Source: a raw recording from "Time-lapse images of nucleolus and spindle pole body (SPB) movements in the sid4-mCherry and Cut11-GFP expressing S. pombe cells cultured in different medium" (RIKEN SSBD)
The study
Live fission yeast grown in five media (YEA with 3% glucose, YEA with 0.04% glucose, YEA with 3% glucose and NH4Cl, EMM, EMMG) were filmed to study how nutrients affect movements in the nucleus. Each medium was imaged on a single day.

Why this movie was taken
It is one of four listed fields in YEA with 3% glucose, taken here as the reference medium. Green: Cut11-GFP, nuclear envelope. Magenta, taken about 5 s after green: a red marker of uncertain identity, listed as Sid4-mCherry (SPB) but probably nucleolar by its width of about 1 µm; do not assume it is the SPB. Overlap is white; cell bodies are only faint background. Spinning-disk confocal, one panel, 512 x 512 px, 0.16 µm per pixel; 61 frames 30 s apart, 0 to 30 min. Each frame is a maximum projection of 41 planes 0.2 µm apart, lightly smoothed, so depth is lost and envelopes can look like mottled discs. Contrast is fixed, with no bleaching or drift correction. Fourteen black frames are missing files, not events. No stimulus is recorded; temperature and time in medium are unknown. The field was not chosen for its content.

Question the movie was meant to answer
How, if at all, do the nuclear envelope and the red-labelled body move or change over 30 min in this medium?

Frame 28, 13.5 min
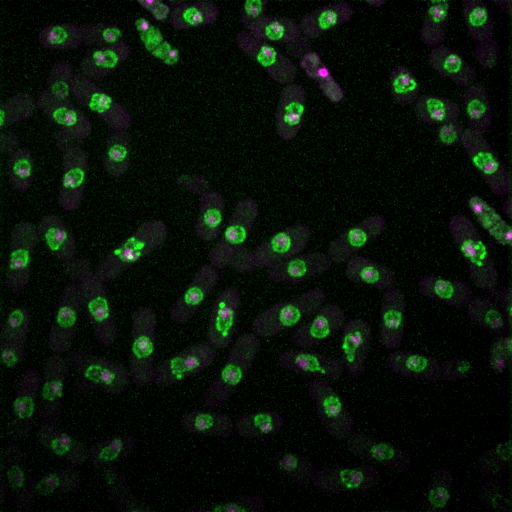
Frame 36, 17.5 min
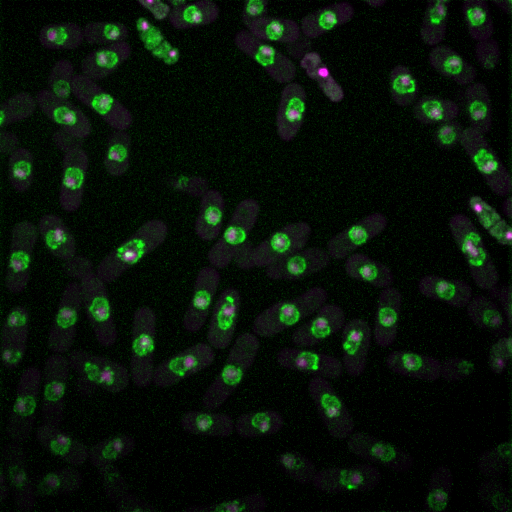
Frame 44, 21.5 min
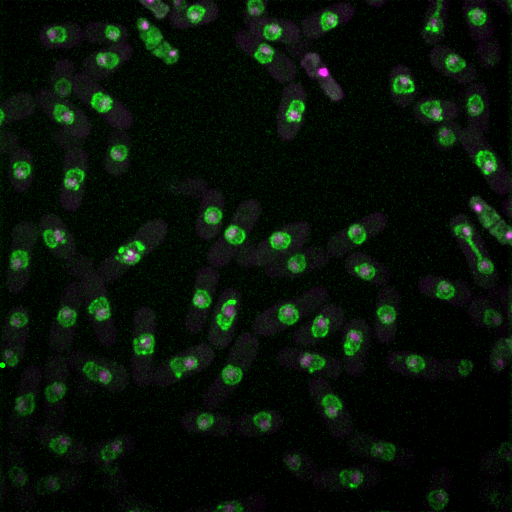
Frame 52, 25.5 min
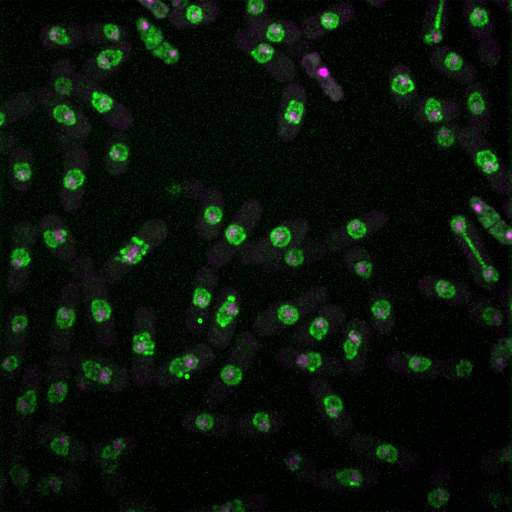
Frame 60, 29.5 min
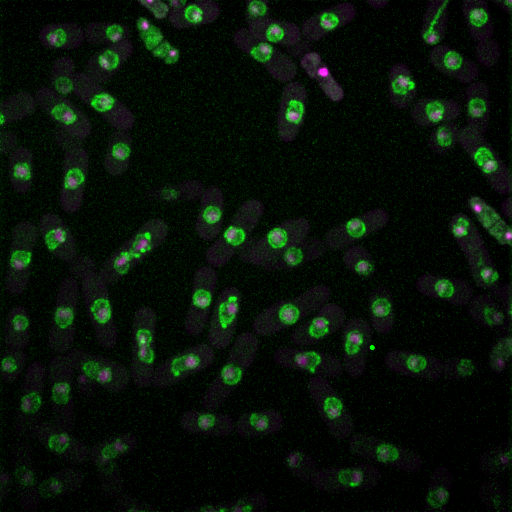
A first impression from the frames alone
A brief envelope tail leaves a lasting Cut11 spot at its base. Frames: the nucleus has no prominent spot here at 12.0 to 12.5 min, sends out a thin beaded tail at 13.5 min, and has retracted it by about 14.5 to 15.5 min. A bright Cut11 spot then stays on the same flank in most frames to 30.0 min. The smooth points on the early teardrop nucleus (1.0 min) and the lower nucleus (12.0 min) leave no such spot. Inference: a thin tether may gather pores or fold membrane into a stable patch, while a broad point relaxes fully, so the envelope would keep a record of a pull. Alternatively, a pre-existing pore cluster or the spindle pole body was pulled out and returned.

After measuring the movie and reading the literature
Nuclear membrane tail, then a lasting bright bud
In one yeast nucleus a thin membrane tail appeared for about a minute and was followed by a bright, bud-like spot on that side for about 15 minutes, but most other protrusions left no such spot and similar buds exist without a visible tail, so it is not shown that the pull made the spot.

In one fission yeast nucleus, not visibly dividing, a thin beaded tail of envelope appears at 13.5 min on the side away from the red body. It shortens within a minute, and a bright Cut11 bud then stands on that flank from 14.5 to about 30 min. The compact-peak score rises from 0.98 to 1.53, the largest sustained step among 214 tracks in six movies, though the nucleus was chosen beforehand. Red bleed-through, bleaching and loose debris do not explain it.

Whether the pull made the bud is untested. That needs raw planes, a second pore protein, an SPB marker, tubulin and faster frames, none available. In the projection, folded or end-on membrane could look brighter without more Cut11, and some peaks are clipped.

The counts do not support a rule. Of 45 usable protrusion events the median change in spot score is zero, and only this one shows a thin tail followed by a lasting spot. Two other clear thin protrusions left nothing, in 5.5 and 3 min of follow-up. One neighbour gives a weaker, gradual second case. A directional test of 89 events also has a median of zero, with a slight excess of large rises (5 above the null 99th percentile), but it misassigned the target and cannot count strongly either way. None of the five other movies gave a verified repeat.

The description also needs adjusting. The pole was already Cut11-rich, once as bright in a small aperture as the later spot. A compact patch lay at the later position one minute before the tail peaked, but in a single frame and not clearly above earlier fluctuations. The bud shifts along the flank and protrudes like a shortened tail tip.

My leading reading, about 40%, is a Cut11-rich bud that can extend into a tail and shorten. Two other nuclei carry persistent spots throughout, and one looks repeatedly drawn out. Against this, no lasting bud preceded the tail here, and brightening came with shortening, so gathering by the pull keeps about 25%. Cut11 at a mitotic spindle pole body is less likely because no division follows in 15 min; a second vertex in three frames keeps it open.

The record does not mention this, and no paper was found. The nearest paper opened, PMC4490570, used the same marker and reports microtubule-driven fluctuations and drug-induced tubules, some nuclei never regaining a sphere. What is left as new is a single untreated nucleus in which a tail is followed by a lasting Cut11 bud.

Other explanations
1. The pull gathers pores or folds membrane into a stable patch ('memory'), about 25%. For: order of events; brightening during shortening; nuclear total Cut11 roughly constant (about 103-114) while the spot's share rises; one neighbour (main track 35) has a bead tail at 12.5 min, then a spot at that end, sector 0.65 to 0.84, reaching about 1.1 late, gradual and between the null 95th and 99th percentiles. Against: of 45 usable automatic protrusion events, median change in spot score is 0.00, and the target is the only one in which I see a thin tail followed by a lasting spot; the other two with large rises (other3 track 47, main track 48) show no clear thin tail. Two clear thin protrusions left nothing, though follow-up was short: other2 track 17 f50 (0.69 to 0.67, 5.5 min) and main track 51 f55 (0.97 to 0.92, 3 min). A second, directional test of 89 events has median 0.00, 9 above null 95% and 5 above null 99%, a slight excess over chance (about 4-5 and 1), but it entered the target under the wrong direction (f26, 215 degrees) and so fails its positive control.
2. Interphase SPB site or old pore cluster pulled out and returned, about 18%. For: side opposite the red body; fluctuations larger near the SPB (PMC6829894). Against: no persistent compact spot before; pores are excluded around SPBs (PMC8967992). No SPB marker.
3. Cut11 on the SPB at mitotic entry, about 10%. For: Cut11 marks SPBs then (PMC4490570), bright spots precede anaphase here (main track 28), and a second vertex appears at f43, f60, f61. Against: no elongation in 15.5 min; the spot protrudes.
4. Nucleophagy-type protrusion, about 4%. Described after nitrogen starvation, usually with release; here rich medium and no release.
5. Artefact of projection, folding or debris, about 3%: attached for about 15 min, no red match.

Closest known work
Nearest, PMC4490570 (passages opened). Same: Cut11-GFP in S. pombe, microtubule-driven envelope fluctuations; abundant tubules after trichostatin A that disappear with MBC while nuclei do not fully regain a sphere; abstract proposes transient and long-lived shape changes. Differs: tubules came with a drug, and no Cut11 spot outlasting a tail in the passages read. Left as new: one untreated nucleus in which a tail is followed by a lasting Cut11 bud.
PMC6829894 (passages opened): review; wild-type response to microtubule-scale force is elastic with quick recovery, lasting deformation in tether mutants. No Cut11 bud.
PMC8967992 (opened): pore clusters in nup132 and nem1 mutants, rare ring clusters in wild type, fewer pores over the nucleolus, exclusion at SPBs. No link to a tail.
PMC13201548 (opened): nitrogen-starvation envelope protrusions following receptor puncta, often released. Different condition and markers.
PMC7264229, PMC6478680, PMC1993828 (abstracts only, not opened): envelope-ER boundary, membrane flow, vesicle-like mechanics.

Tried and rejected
- An opened-mask protrusion length and a bead detector flagged rim texture and lobes in most nuclei; not used.
- The radial-profile detector peaks on the target at f28 but also fires on lobed, static and some mitotic nuclei (a check montage), so its event sets are impure; the 89-event directional version misassigned the target.
- Field-wide jolt: three neighbouring nuclei have tails at 12.5-13.5 min; mean protrusion at f26-f28 is 2.59-2.65 against 2.1-2.7 in nearby frames, and nuclei with excess >=6 px are 7 at f28 and 6 at f29 against 2-5. Weak, not excluded.
- Main track 42's rise at f28 (0.72 to 1.02, above null 99%) was not counted as a repeat because, judged by eye in the angular plot, an existing bright spot moved into that sector.
- Main track 61 was not counted: score about 3 from near the start of its track at f17.
- Main track 43, second-largest step (0.46), was not inspected by eye.

